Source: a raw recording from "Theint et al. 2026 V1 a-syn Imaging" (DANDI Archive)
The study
Thy1-jRGECO1a mice had primary visual cortex (V1) injected with alpha-synuclein pre-formed fibrils, which seed aggregates like those in Lewy body dementias, or a control solution. They were imaged awake through a cranial window over the following months, to study spontaneous and visually evoked activity.

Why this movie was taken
It is one of many recordings, not chosen for what it shows. The head-fixed mouse views gratings 4 months after injection; the file does not say which injection. By protocol, gratings in one of 8 directions appear to the opposite eye for 1 s, with 3 s of gray between; onset times and directions are not given. Upper layers of V1; depth not stated. Left: jRGECO1a fluorescence, brighter when neurons and processes fire; it does not report aggregates. Right: same field, dF/F against each pixel's 30th percentile in this clip, black 0% to white +60%, smoothed; faint flickering grain is photon noise. Excerpt of 600 of 1500 raw frames at 10 Hz, 4 averaged per frame (0.4 s), 0 to 59.6 s. Pixels 1.1 µm. Rigidly aligned; motion in depth and any bleaching remain uncorrected. Orientation may be rotated or mirrored.

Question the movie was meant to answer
Which neurons and processes, if any, change in fluorescence during grating viewing, when, and where in the field?

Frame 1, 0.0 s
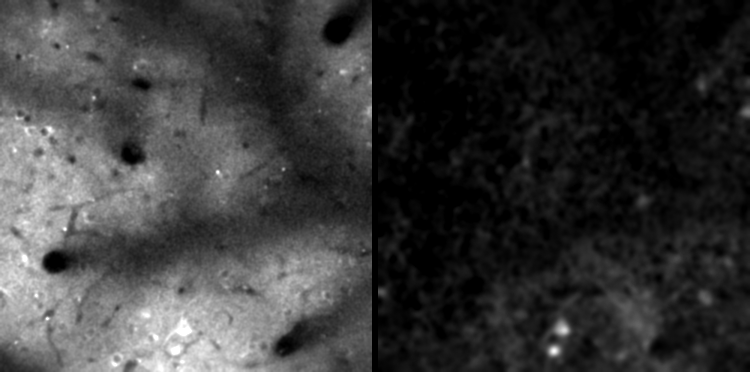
This is the upper V1 of an awake mouse, mostly neuropil: a dense felt of dendrites and axons with a few cell bodies, some of them rings because the indicator is largely kept out of the nucleus. Thy1 drives jRGECO1a mainly in excitatory pyramidal neurons, so inhibitory cells and glia are largely invisible here. When a neuron spikes, calcium enters through voltage-gated channels, binds the sensor and brightens it, then is cleared over hundreds of milliseconds. Unlabelled blood leaves penetrating vessels as dark holes, and surface vessels probably cast the broad dark bands.

In healthy mouse V1, a grating drives cells tuned to its direction, while running and arousal also change activity. The recording asks which of these neurons still respond four months after injection; neither the treatment nor aggregates can be read from this image.

At the start, activity is sparse. Two neighbouring somata, one triangular and pyramidal-looking, are well above their own baselines, so they have probably just fired. Beside them a patch of neuropil glows weakly, with faint streaks that are probably dendrites, and a few small spots are slightly raised elsewhere. Most of the remaining tissue is near baseline. Without stimulus times, this activity could be evoked or spontaneous.

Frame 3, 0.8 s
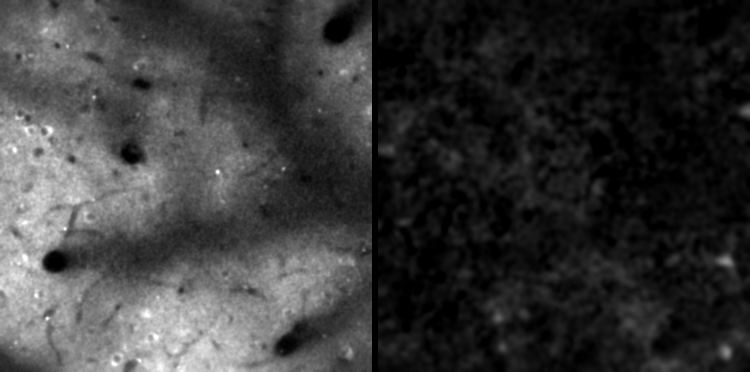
The two neighbouring somata are now clearing calcium. The rounder one falls from about 39% above baseline to 16% at 0.4 s and 8% at 0.8 s; the triangular one falls from 38% to 13% and then close to baseline. Losing more than half per frame is what neurons that have stopped spiking should show with this sensor: in V1 of anaesthetised Thy1-jRGECO1a mice the signal halves in about 0.11 to 0.18 s after a grating's last response peak (PMC6181368). Both had probably just fired. Faint traces of both cell bodies remain in raw fluorescence while the capillaries beside them keep their outline, so they went quiet rather than leaving the plane.

The neuropil patch beside the nearby penetrating vessel lasts longer, is most distinct at 0.4 s, then fades by 0.8 s. It probably reflects summed calcium in many fine dendrites and axons. By 0.8 s two small spots have risen near the field's edge on the far side of that vessel, one overlying a visible soma, which probably fired. Most labelled tissue stays quiet, with no strong field-wide rise yet.

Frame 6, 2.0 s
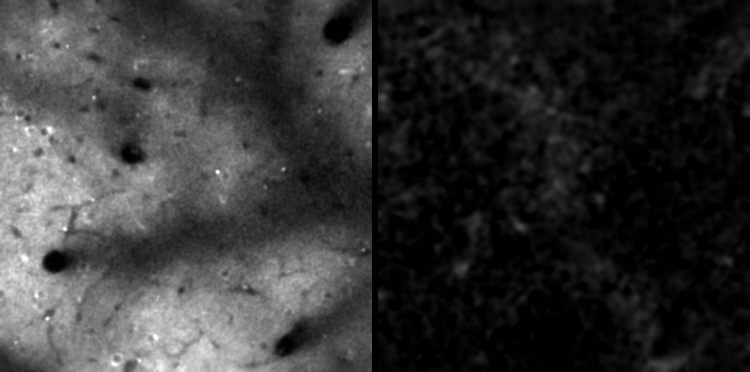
One small structure near the field's edge, probably part of a neuron, carries a calcium transient: jRGECO1a climbs there from 0.4 s, peaks at 1.2 s about 30% above baseline and is almost back by 2.0 s. That duration fits repeated spiking over about a second rather than one spike, but no clear soma is outlined in the raw image, so it could be a dendrite or a small piece of a cell. A second spot with a short, process-like tail rises at 1.2 s and falls by about half at 1.6 s.

The soma that rose at 0.8 s dims through 1.2 s and merges with the neuropil, as a neuron does when it stops firing and its resting fluorescence is no brighter than its surroundings. Its loss from the raw image is therefore the same event as its falling signal, not separate evidence of movement. Capillaries keep their contrast and fixed bright puncta their brightness at 2.0 s, so the plane appears to have held. The neuropil shows only weak, patchy changes.

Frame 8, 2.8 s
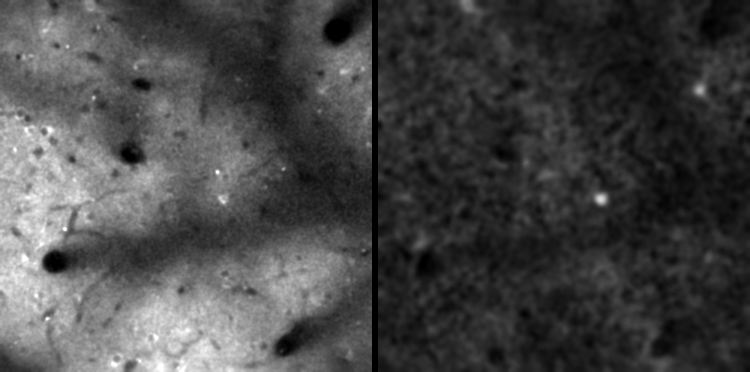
The neuropil now brightens together across much of the field, the first widespread rise so far. Most tissue lifts above baseline at 2.4 s and further at 2.8 s, while penetrating vessels remain dark, so this is not simply screen light reaching the detector. It is probably the summed activity of many dendrites and axons, as a grating or a rise in arousal would produce. In V1 of other mice, neuropil responds to drifting gratings more reliably than neighbouring somata do (PMC5519560). One rise without stimulus times cannot separate the two causes.

One small triangular cell body stands out, at its peak at 2.4 s and only slightly dimmer at 2.8 s. That fast rise and slower fall suit a pyramidal neuron that keeps spiking. A neuron at the field's edge brightens with the neuropil; its slanting process, probably a dendrite, is clear at 2.4 s and mostly faded by 2.8 s, although the body stays raised. The spot that flickered at 1.2 s rises again at 2.8 s.

Capillaries and fixed puncta change little, so movement in depth is not needed to explain these events, although a small shift cannot be excluded.

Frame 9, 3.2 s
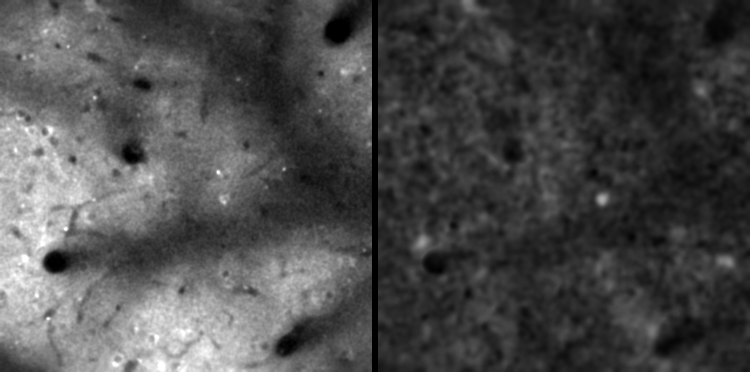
The neuropil reaches the top of its shared rise in this third frame, so many dendrites and axons are active together for about a second. That would suit sustained input from a grating or raised arousal. The small triangular soma is still about 30% above baseline 0.8 s after it lit up. With an indicator whose signal should halve well within one frame, this slow dimming points to continued spiking rather than slow clearance.

The small spot that rose at 2.8 s has dimmed, while the edge structure active at 1.2 s rises again. Beside a penetrating vessel, a compact patch that began to brighten at 2.8 s is now about 30% above baseline, and in raw fluorescence it has the outline of a triangular cell body with a process. It is probably a pyramidal neuron firing with the neuropil. The neighbouring lumen keeps its position and is not darker than before; it only looks darker because the tissue around it has brightened. A weaker, broader glow beside another penetrating vessel is probably local neuropil activity.

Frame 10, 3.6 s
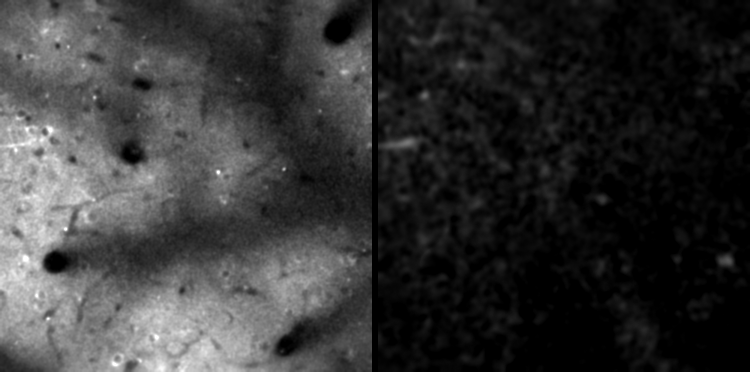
The shared neuropil rise ends here: most tissue falls to or near its baseline within one frame, after about 1.2 s above it. The small triangular soma drops with it to a faint glow, and the triangular neuron beside the penetrating vessel falls from about 30% to 9%. A common end across neuropil and somata is what the end of a shared drive would give, and the fall is not too fast for calcium, because this indicator's signal can halve more than twice in one frame. A rise of this length fits a 1 s grating, but a single episode without onset times cannot establish that.

A straight, thin process, probably a dendrite, brightens at the field's edge beside a cluster of somata and is distinct in raw fluorescence too. It is probably carrying a calcium transient of its own as the rest quietens. The small spot at the opposite edge stays raised, about 15% against 26% before, so that structure outlasts the neuropil rise. Nearby capillaries stay sharp, so a focus change is not the likeliest cause.

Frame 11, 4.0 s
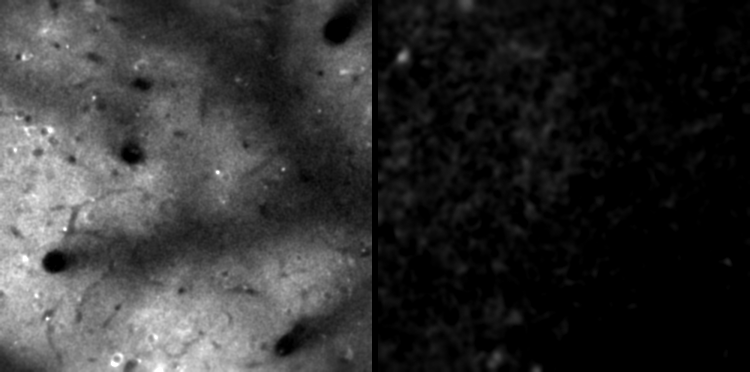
The neuropil stays at or near baseline, so the shared rise has not resumed. The straight process that brightened at 3.6 s is lost within one frame. A brief dendritic calcium transient could clear that fast, because one frame lasts two or more half-decay times of this indicator; a local shift is possible but not required, and the surrounding vessels and somata keep their places.

One compact spot near the opposite corner is now clearly raised and has a bright counterpart in the raw image. It could be a small cell body or a piece of a neuron that has just fired. A ring-shaped soma near another edge is weakly raised; because it was already visible at 3.6 s, a small calcium increase is plausible there. The spot that outlasted the neuropil rise has almost faded, completing a decay over about 0.8 s.

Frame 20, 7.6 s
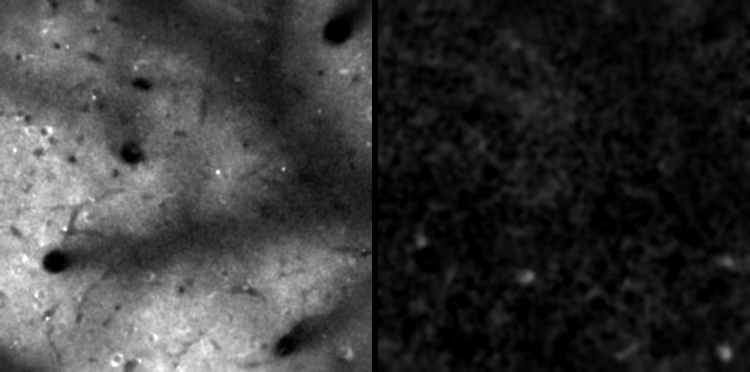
The neuropil rises together twice more, briefly at 5.6 s and for longer at 6.8 to 7.2 s, falling back between and again by 7.6 s. The longer rise peaks 4.0 s after the one at 3.2 s, which matches the protocol's 4 s grating cycle and, with the same roughly 1 s length, makes visual drive a serious candidate for both. The 5.6 s rise falls between and is probably spontaneous or arousal-linked. The triangular neuron beside the penetrating vessel, active at 3.2 s, is raised again at 6.8 to 7.2 s, so the same cell joins both longer rises.

A compact structure at the field's edge, probably a soma, gives the strongest calcium signal. It is bright by 5.6 s, strongest at 6.4 to 6.8 s, and fades through 7.2 and 7.6 s. It stays bright while the surrounding neuropil falls and rises, so it spikes on its own schedule. Another edge neuron fires strongly at 5.2 to 5.6 s.

Midfield, one spot at 4.8 to 5.2 s gives way to a neighbour at 5.6 s with faint side processes, perhaps dendrites, which dims over the next second. At 7.6 s only a few small structures stay raised, so activity is sparse again.

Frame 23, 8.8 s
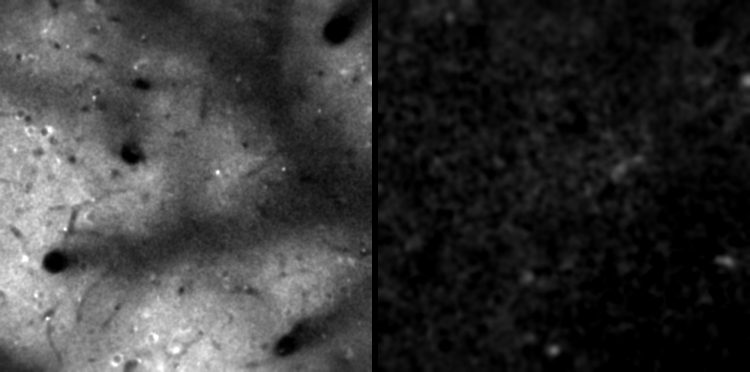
Activity stays sparse, with a few small structures changing and no shared neuropil rise. Near the field's edge, one spot peaks at 8.0 s, drops sharply at 8.4 s and partly recovers at 8.8 s. Two short bursts would do this, because the indicator clears fast enough to separate events 0.8 s apart. The soma near the corner and a midfield spot also drop at 8.4 s; both were already declining, so a common end to weak shared input is enough. A small triangular structure, perhaps a soma with a short process, appears near the corner penetrating vessel at 8.0 s, weakens at 8.4 s and is essentially gone by 8.8 s, a plausible brief transient.

By 8.8 s a faint elongated pair of spots, perhaps a dendrite, and a compact spot elsewhere are raised. The branching capillary and the fixed puncta are unchanged, so these are more likely local calcium signals than structures entering the plane. The neuropil on the corner-vessel side quietens more than the rest, which suits reduced local activity.

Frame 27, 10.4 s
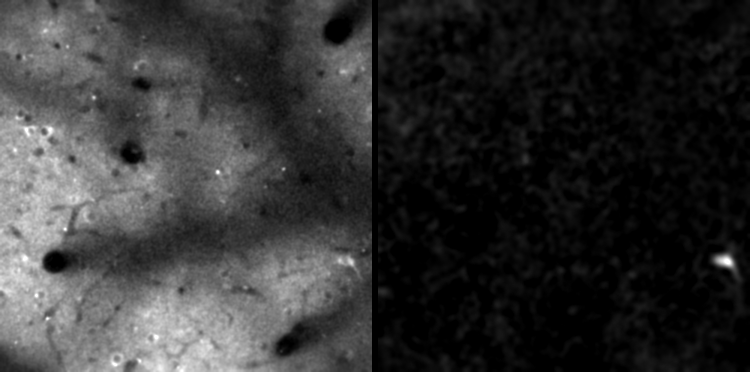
One neuron at the field's edge, on the side of the two corner penetrating vessels, now dominates while the rest of the tissue quietens. It is the compact cell that led at 6.4 s. Its body stays modestly raised from 8.8 to 9.6 s, jumps at 10.0 s and brightens further by 10.4 s, close to its earlier peak. A thin process, probably a dendrite, lights up with it, and both are distinct in raw fluorescence. A burst of spikes that loads soma and dendrite with calcium explains this build-up.

The neuropil rises only slightly at 9.2 s, then falls and is lowest at 10.0 s, just as this cell jumps, so shared brightening cannot explain it. Capillaries and fixed bright puncta keep their contrast through the jump, which makes movement into focus unlikely. The midfield pair and the compact spot weaken by 9.2 s and are lost by 9.6 s.

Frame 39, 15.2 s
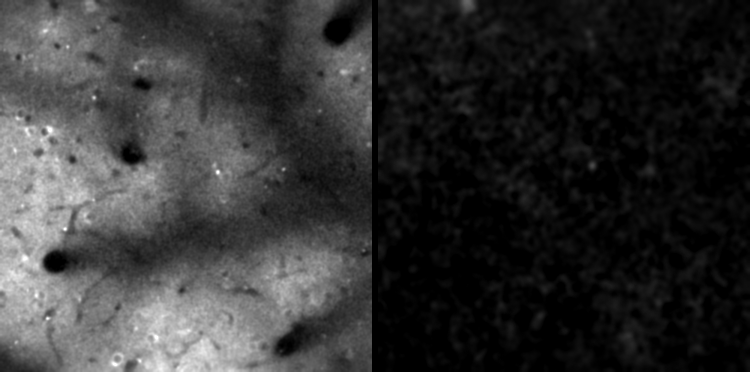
The neuron at the field's edge clears its calcium step by step, from about 46% at 10.4 s to 28% at 10.8 s and 14% at 11.2 s, even as the surrounding neuropil brightens. That decay supports a burst of spikes. Its body returns more weakly at 12.8 s, probably a smaller burst.

The neuropil rises together at 10.8 to 11.2 s and again, more weakly, at 14.4 to 14.8 s. With the rises at 3.2 and 7.2 s these make four in a row about 4 s apart, the spacing of the gratings, so a visual response is now likely even though the onsets are unknown. A neuron at the opposite edge brightens with both.

The triangular soma that was raised at 0.0 s, with its short process, becomes active at 11.2 s, peaks at 11.6 s at about 52% and decays through 29% at 12.0 s to 11% at 12.4 s. A short burst fits well; the capillary looping beneath it and the ring-shaped soma beside it look the same before, during and after. Branching streaks beside the nearby corner vessel, clear only at 11.2 s, may be dendrites.

The neuropil is lowest at 13.6 to 14.0 s. By 15.2 s only small spots are raised.

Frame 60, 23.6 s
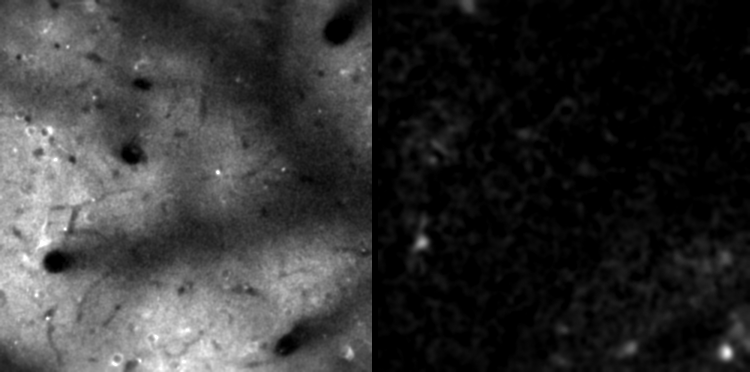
V1's neuropil keeps a steady beat of shared rises, at 18.4 to 19.2 s and 22.8 to 23.2 s, again 4 s apart and in step with the earlier ones. Grating-evoked input is the simplest explanation for rises so regular. A weaker glow confined to the neuropil around the elongated corner vessel at 20.8 s falls outside the beat and is probably local or spontaneous activity.

Single neurons join selectively. The triangular, branched cell beside the opposite penetrating vessel is silent in the rises near 11 and 15 s but fires at 18.8 to 19.6 s and 22.8 to 23.6 s, about 16 s after its two earlier responses. That selectivity is what a neuron tuned to some grating directions would show. The vessel and capillary beside it hold still.

Other cells fire off the beat. A ring-shaped soma is strongly raised from 17.6 to 18.8 s. Several spots are raised at 20.0 s and lost by 20.8 s, when a midfield spot peaks at about 28% before falling to 11% and 4%, a clean calcium decay. The triangular cell with a curved process flares at 22.0 s and drops to about 15% by 22.4 s, as a brief burst would. At 23.6 s a soma near the corner is strongly raised and probably firing.

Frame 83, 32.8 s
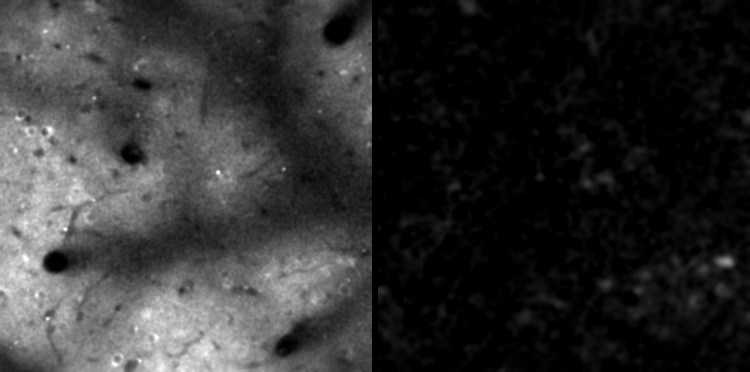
V1's clearest single event here is in the triangular, pyramidal-looking neuron that flared at 22.0 s. Its soma and curved process, probably a dendrite, are raised from 28.0 s, strongest at 29.2 s just as the surrounding neuropil falls, dimmer by 29.6 to 30.0 s, and raised again at 30.4 s before ending at 30.8 s. A train of spikes over about two seconds followed by a second short burst explains this. The capillary and ring-shaped soma beside it are unchanged when it is bright, so it is firing rather than moving through focus.

The neuropil rises across the field at 26.8 to 27.2 s and 30.4 to 31.2 s, keeping the 4 s beat expected of gratings. A separate, weaker rise at 28.0 to 28.8 s lies between them and may be spontaneous or arousal-linked. The branched neuron beside the opposite vessel stays quiet in both beats, so the rises do not recruit every cell each time.

A midfield soma is raised at 26.0 to 26.8 s, and one at the far edge at 30.8 to 31.2 s. By 32.0 s the tissue is very quiet, and at 32.8 s one small spot near the elongated corner vessel stands out with weak patches midfield.

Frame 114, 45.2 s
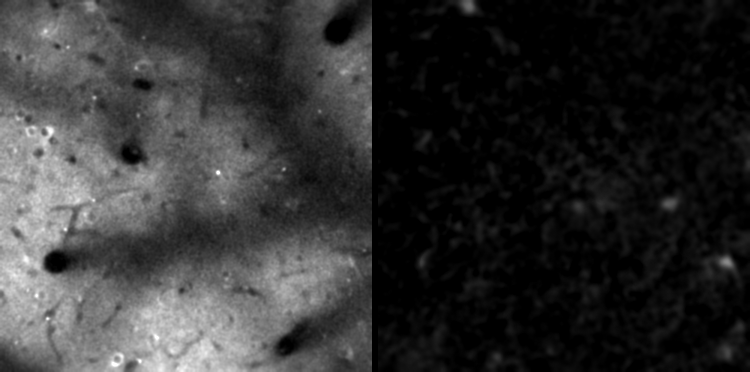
V1's neuropil gives the strongest shared rise since the first few seconds at 34.4 to 35.2 s, then falls to its quietest state yet by 36.4 s. Further rises at 38.8 to 39.2 s and 42.8 to 43.2 s keep the 4 s beat that suits repeated gratings; one at 36.8 to 37.6 s lies outside it. Their size varies several-fold, as differing directions or changing arousal could produce.

The branched neuron beside the opposite vessel fires again at 34.8 to 35.2 s, 16 s after its response at 19.2 s, and is raised more weakly near 37 s. Another soma near the far edge builds from 33.2 to 34.4 s, and a midfield one flares at 38.0 s.

Two neurons near one field edge light up together at 43.2 s: a ring-shaped soma and a triangular, pyramidal-looking cell with a short process, nearer the elongated corner vessel. Both fall from about 45% to 25% at 43.6 s, while neuropil is already near baseline, and fade further by 44.0 s. Matching decays fit spiking in both, perhaps from shared input.

A corner soma is strongly active from 40.4 to 41.6 s and lost by 42.4 s. By 45.2 s the spot seen at 32.8 s is raised again, now with a faint process, suggesting one recurrently active neuron.

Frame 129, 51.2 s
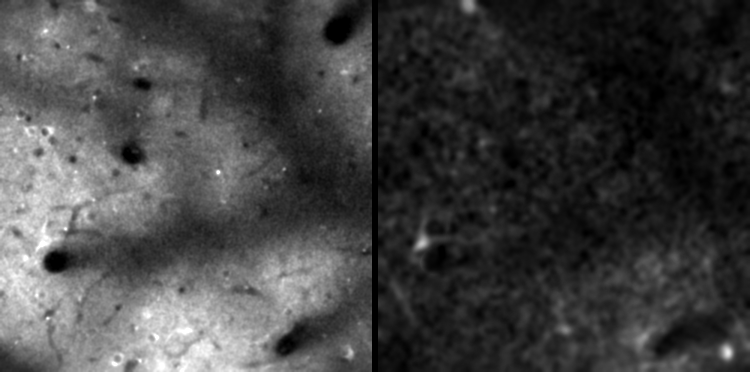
V1 ends this stretch with a strong neuropil rise at 50.8 to 51.2 s, greatest around the elongated corner vessel. With the weaker rise at 46.8 to 47.2 s it keeps the 4 s beat expected of gratings; a small one at 48.8 s falls outside. The lumens of that vessel and the opposite one do not darken; they only look black against brighter tissue, so neuropil calcium is the better explanation.

The corner soma gives the largest cellular signal, peaking at 46.0 s at about 54% and decaying through 48%, 31% and 16% by 47.2 s, as a spike burst that winds down would. It is raised again at 51.2 s. A midfield neuron also fires: its compact body brightens sharply at 49.6 s while neuropil is low, then stays about half as bright through 50.8 s as neuropil rises, and is lost by 51.2 s.

The recurrent edge spot returns at 49.2 to 49.6 s. The triangular cell with branching processes beside the opposite vessel fires at 50.8 to 51.2 s, again 16 s after its last beat-locked response. The vessel and the capillary branch beside it hold their place, so this is probably the same neuron responding again.

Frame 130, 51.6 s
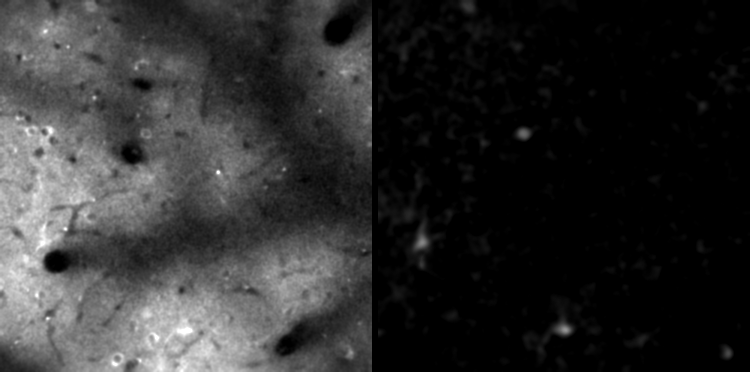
V1's shared neuropil signal ends within one frame, leaving a few separate neurons raised. The glow around the elongated corner vessel vanishes in 0.4 s. That is abrupt but within the reach of calcium clearance in these mice, where the signal can halve more than twice in a frame, so the end of a shared input explains it. The vessels and fixed puncta show no matching shift.

Against this fall, a soma between the two lower vessels holds at about 23% above baseline, unchanged from 51.2 s, with short processes, probably dendrites. It stands out because the neuropil around it has gone quiet, so it is still spiking after the shared input stopped. It is the triangular cell that fired at 11.6 and 29.2 s. A midfield ring-shaped soma is also rising, from about 10% to 15%; a ring is how a firing cell looks when the indicator is kept out of the nucleus.

The triangular cell beside the opposite vessel stays raised, dimmer and without its sideways branch, as a neuron winding down would be. The corner soma fades sharply.

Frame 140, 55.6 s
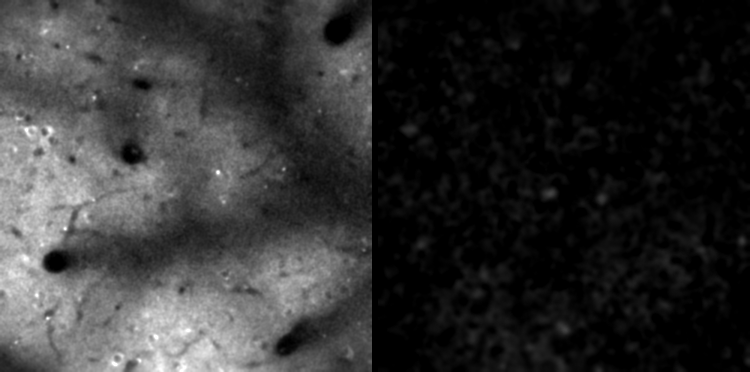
V1 falls almost silent between two short bouts of activity. The midfield ring-shaped soma and the triangular soma between the two lower vessels both stay raised to 52.4 s, then fade to background by 52.8 s. Two neurons that stop firing close together would do this. The triangular soma leaves a faint trace in raw fluorescence, beside an unchanged capillary and ring-shaped neighbour, so it has not left the plane. The triangular cell beside the opposite vessel had faded by 52.4 s.

The neuropil glows weakly around the elongated corner vessel at 53.6 s, quietens by 54.4 s, then brightens across the field at 54.8 s, more on the opposite side. This is the next step of the 4 s beat, though weaker than at 51.2 s, and the triangular cell beside the opposite vessel fires with it at 54.8 to 55.2 s, as it did in neighbouring beats at 3.2 and 7.2 s and at 19.2 and 23.2 s. Much of the neuropil rise has subsided by 55.6 s.

One midfield soma rises at 54.4 s while neuropil is low, peaks at 54.8 s at about 29%, falls to 17% and leaves a faint glow at 55.6 s. A brief spike burst fits.

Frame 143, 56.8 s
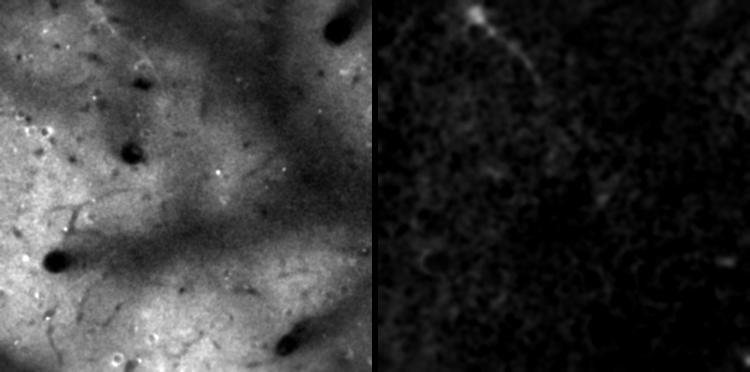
V1 passes from near silence to one conspicuous neuron. The neuropil is almost uniformly at baseline at 56.0 s, then recovers weakly by 56.4 s, mainly on the side away from the corner penetrating vessels; this small rise is off the 4 s beat. As it does, a cell at the field's edge begins to show, and by 56.8 s its compact body and a long, thin process, probably a dendrite, are clearly raised. A spike burst filling both with calcium explains this. The same edge neuron has brightened in most of the shared neuropil rises so far, so it is often active.

The ring-shaped soma and vessel lying along the process look the same before and after, and the lower capillary branch keeps its contrast within noise, so movement into focus is the weaker reading.

Near the midfield penetrating vessel, a small body with a short tail is bright only at 56.4 s and leaves a faint glow at 56.8 s. A brief calcium transient is plausible, because this indicator can lose most of its signal within one frame.

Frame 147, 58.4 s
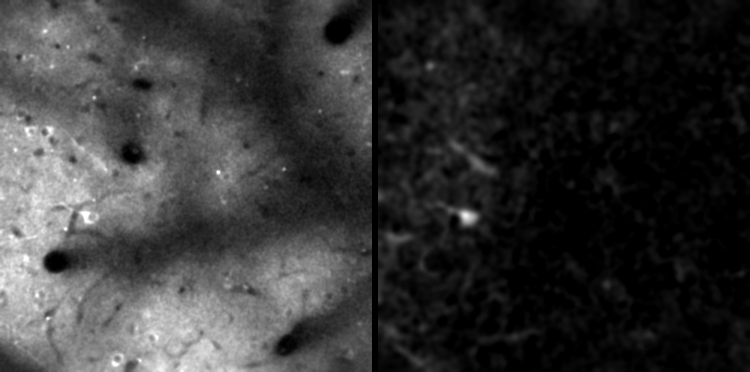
V1 goes quiet, then activity returns on one side of the field. The edge neuron's long process dims by 57.2 s, still traceable in raw fluorescence, and is lost by 57.6 s. That two-step loss is compatible with calcium clearing after a short burst. The triangular cell beside the lower penetrating vessel brightens at 57.2 s alone, about 2 s after its response at 55.2 s and off the 4 s beat, so not all of its activity follows that rhythm.

After near silence at 57.6 s, a soma beside the branching capillary rises weakly at 58.0 s and strongly at 58.4 s, to about 42% above baseline, with a short process that is probably a dendrite. Its ring-shaped body was already visible in raw fluorescence before it brightened, and the capillary next to it is unchanged, so spiking that loads it with calcium is the best explanation. A separate straight process brightens on the same schedule, other fine streaks appear, and neuropil lifts weakly only on this side, which suits shared local input.

